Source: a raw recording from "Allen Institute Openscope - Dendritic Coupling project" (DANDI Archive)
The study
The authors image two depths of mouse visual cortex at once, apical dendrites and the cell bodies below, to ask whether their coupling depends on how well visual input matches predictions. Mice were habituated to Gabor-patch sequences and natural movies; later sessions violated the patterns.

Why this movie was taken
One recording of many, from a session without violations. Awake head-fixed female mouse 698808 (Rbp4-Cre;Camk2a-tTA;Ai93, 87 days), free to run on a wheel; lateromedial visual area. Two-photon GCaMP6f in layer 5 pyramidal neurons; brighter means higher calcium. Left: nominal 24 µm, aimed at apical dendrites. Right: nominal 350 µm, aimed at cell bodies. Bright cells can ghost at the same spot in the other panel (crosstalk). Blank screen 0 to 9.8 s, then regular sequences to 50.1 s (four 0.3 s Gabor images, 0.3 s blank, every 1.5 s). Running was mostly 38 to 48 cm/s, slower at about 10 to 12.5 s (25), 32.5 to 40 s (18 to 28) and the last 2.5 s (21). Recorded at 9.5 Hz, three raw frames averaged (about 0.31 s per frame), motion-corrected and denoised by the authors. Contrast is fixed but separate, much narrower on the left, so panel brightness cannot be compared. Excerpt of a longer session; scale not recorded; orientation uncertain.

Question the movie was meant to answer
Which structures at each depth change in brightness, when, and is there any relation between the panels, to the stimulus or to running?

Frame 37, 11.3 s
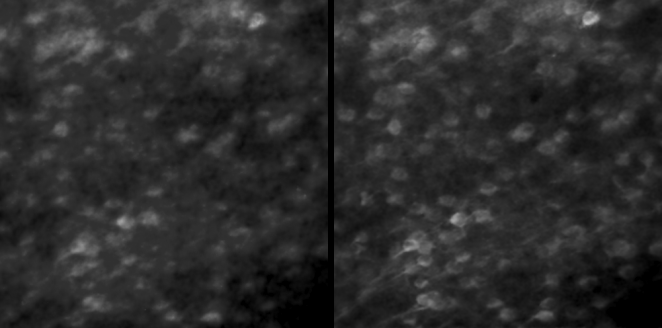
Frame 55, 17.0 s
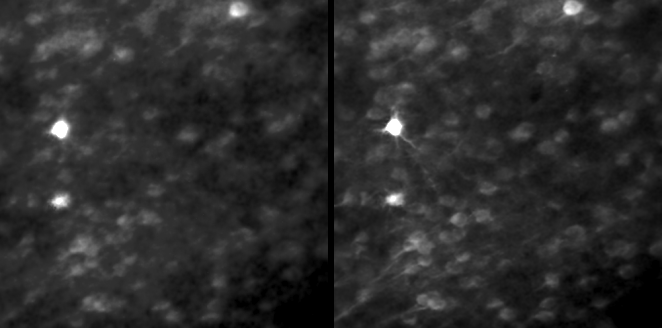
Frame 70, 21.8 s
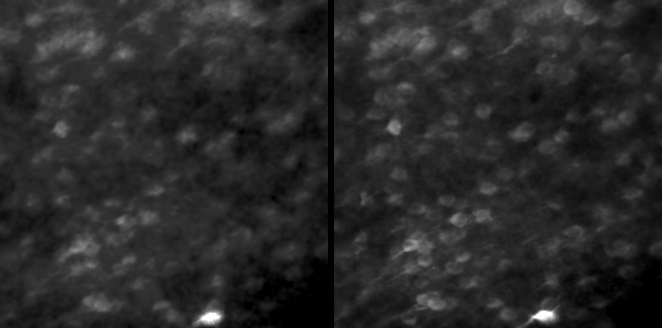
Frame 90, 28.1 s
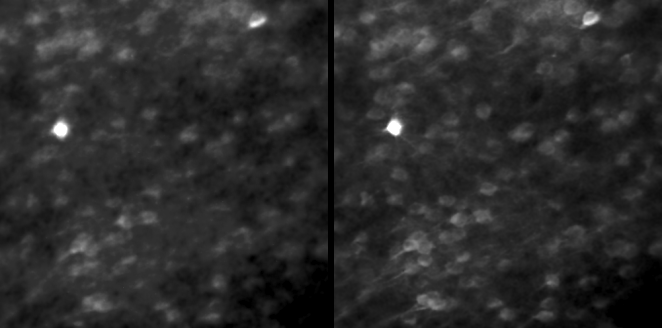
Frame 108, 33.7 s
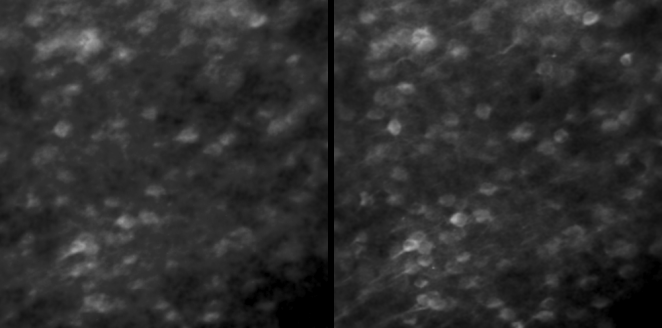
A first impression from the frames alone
All three slow-running periods contain a shared layer 5 rise timed to a sequence onset. The summary rests the state effect on one long episode. Taken together, the notes give three: a small joint rise at 11.7 s (slow at about 10 to 12.5 s), the large one from 33.8 to 34.0 s (slow from 32.5 s), and a rise of the diffuse signal and two regular responders at 47.6 s (slow from about 47.6 s). Slowing, or the arousal change that goes with it, may open a window in which the sequence drives the local population. In the first two cases the rise comes more than a second after slowing, which would suit a gradual state change; the third is almost immediate. Three coincidences are few, joint bursts at 44.8 s came during fast running, and a mechanical shift on slowing could imitate part of the effect.

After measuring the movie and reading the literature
Deep visual cells busier in one slow-running stretch
In one recording from one mouse, deep-layer cells of a secondary visual area were more active, and kept time with a repeating picture sequence, during one long stretch of slower running, but only two of three slowings held a burst near a sequence start and slowing was not shown to be the cause.

The claim that all three slowings hold a shared layer 5 rise timed to a sequence onset fails as stated: two of three do. Nor can this movie show that slowing is the cause. That needs finer wheel speed, pupil, many decelerations and decelerations without pictures, and none is available; no other opened movie contains sustained running.

One event is beyond doubt. The diffuse deep signal starts to jump at about 33.7 s and reaches +97 counts, 18 times its earlier noise. The rise covers 93% of the field, 23 cells start, and half-rise comes 0.16 s after an onset. A smaller rise near 11.3 s is close to an onset but begins slightly early, and the previous onset in the same slowing gave nothing. The third is half complete at 47.03 s, before both the 47.3 s onset and the slow bin. Another rise at 44.4 to 44.8 s, at 34 cm/s, is sharper. The first and third events share one cell; the third shares six of nine with the 44.8 s burst.

What survives is narrower. In the slow epochs cell starts lock to the 1.5 s sequence (vector strength 0.36, p<0.001) and at 13 to 32 s they do not (0.10, p=0.66). Over nine detection settings the slow-minus-fast difference has p from 0.008 to 0.062. Cell starts fall as speed rises (rho -0.80, or -0.68 with time removed), but within the early or late part alone this is not significant. After speed recovers to 34-39 cm/s activity stays raised and locking is not separable from that in the slow stretch (p 0.09 to 0.50). Without the first burst, locking of cell starts is p=0.079, though the diffuse signal remains locked (p=0.017). So a lasting state change from 33.7 s, with slowing as a bystander, is nearly as likely as relief from running-related suppression.

Measured shifts are small, sharpness is steady and motion at the sequence rate is 0.01 to 0.02 pixel. A lasting pattern change at 34 s and a left-panel ramp leave a small axial shift possible. Denoising and averaging may blur times by about a frame, too little to make the large jump. Light leak and epileptiform activity fit poorly.

In stationary animals cell starts locked in none of four Gabor movies and the diffuse signal weakly in two, so low speed alone may not suffice.

The record does not report this and no source paper was found. The nearest known result, PMC5883328, already has running hyperpolarising LM and arousal weakening responses to trains; PMC8967903 finds many higher-area cells less active at speed. This is one more case, in one movie, of a known kind.

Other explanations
1. A state change or slow trend not caused by speed (startle, grooming, pupil), which slowed the animal or merely coincided (about 40%). For: single jump, cell-start rate high to the end of the movie, locking not different at 40-47.5 s. Against: speed relation with time removed (-0.68), event at 11.4 s.
2. Focus shift or brain movement as main cause (about 7%). Against: shifts within 0.15 px, sharpness 0.0207-0.0217, registered right-panel motion at the sequence rate only 0.01-0.02 px in the slow stretch. For: quiet-structure correlation falls from about 0.975 to 0.96 at 34 s and does not recover, and a left-panel ramp of about 2 raw units from near 30.5 s exceeds the crosstalk estimate. A small axial shift is not excluded.
3. Chance alignment of ongoing bursts with onsets (about 5% for the long stretch; quite possible for event 1; best account of event 3).
4. Epileptiform event (about 2%): those are brief, periodic and stereotyped, 0 of 11 Rbp4;Camk2a;Ai93 mice with intact Cre control, but 4 of 4 with germline recombination, not known for this mouse.
5. Screen light or gain (about 1%): right panel rises ~90 counts, left ~2; darkest pixels rise 13, brightest 105.
Processing: averaging three frames gives 4.8 samples per sequence and cannot alias the 1.5 s rhythm (inference). Averaging and denoising could blur times by about a frame, which is enough for the early start of event 1 and could contribute to the early climb of event 3. Excerpting leaves one long slowing and cannot show how usual it is.

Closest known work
Nearest, PMC5883328 (opened, passages): voltage imaging; running speed goes with hyperpolarisation in LM, and arousal reduces phasic responses to stimulus trains. Same area and sign; differs in being widefield voltage, not layer 5 calcium, and in not treating partial slowing within fast running in the passages read. What is left as new is only this single layer 5 example.
PMC8967903 (opened, passages): Allen two-photon data including Rbp4 layer 5 and VISl; sign of speed correlation varies by area, often negative in higher areas (especially VISam, VISpm, VISrl) during stimuli. No alignment to slowing in the passages read; its value for VISl layer 5 was not seen.
PMC5604087 (opened, passages): epileptiform rival.
PMC11281783 (not opened; search result): cholinergic locomotion signal enhances layer 5 responses, which points the other way.
PMC12796763 (not opened; search result): locomotion effects differ among higher areas.

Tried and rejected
Rejected: event 3 as onset-timed; one common cell group in all three events; in-plane motion, lost sharpness, screen light, saturation (at most 0.28% of pixels). Tried and failed to support my reading: slow against 40-47.5 s locking (p 0.09-0.50) and speed relation within the early or late part alone. Left panel not used as evidence about dendrites, since it mostly repeats deep cells.

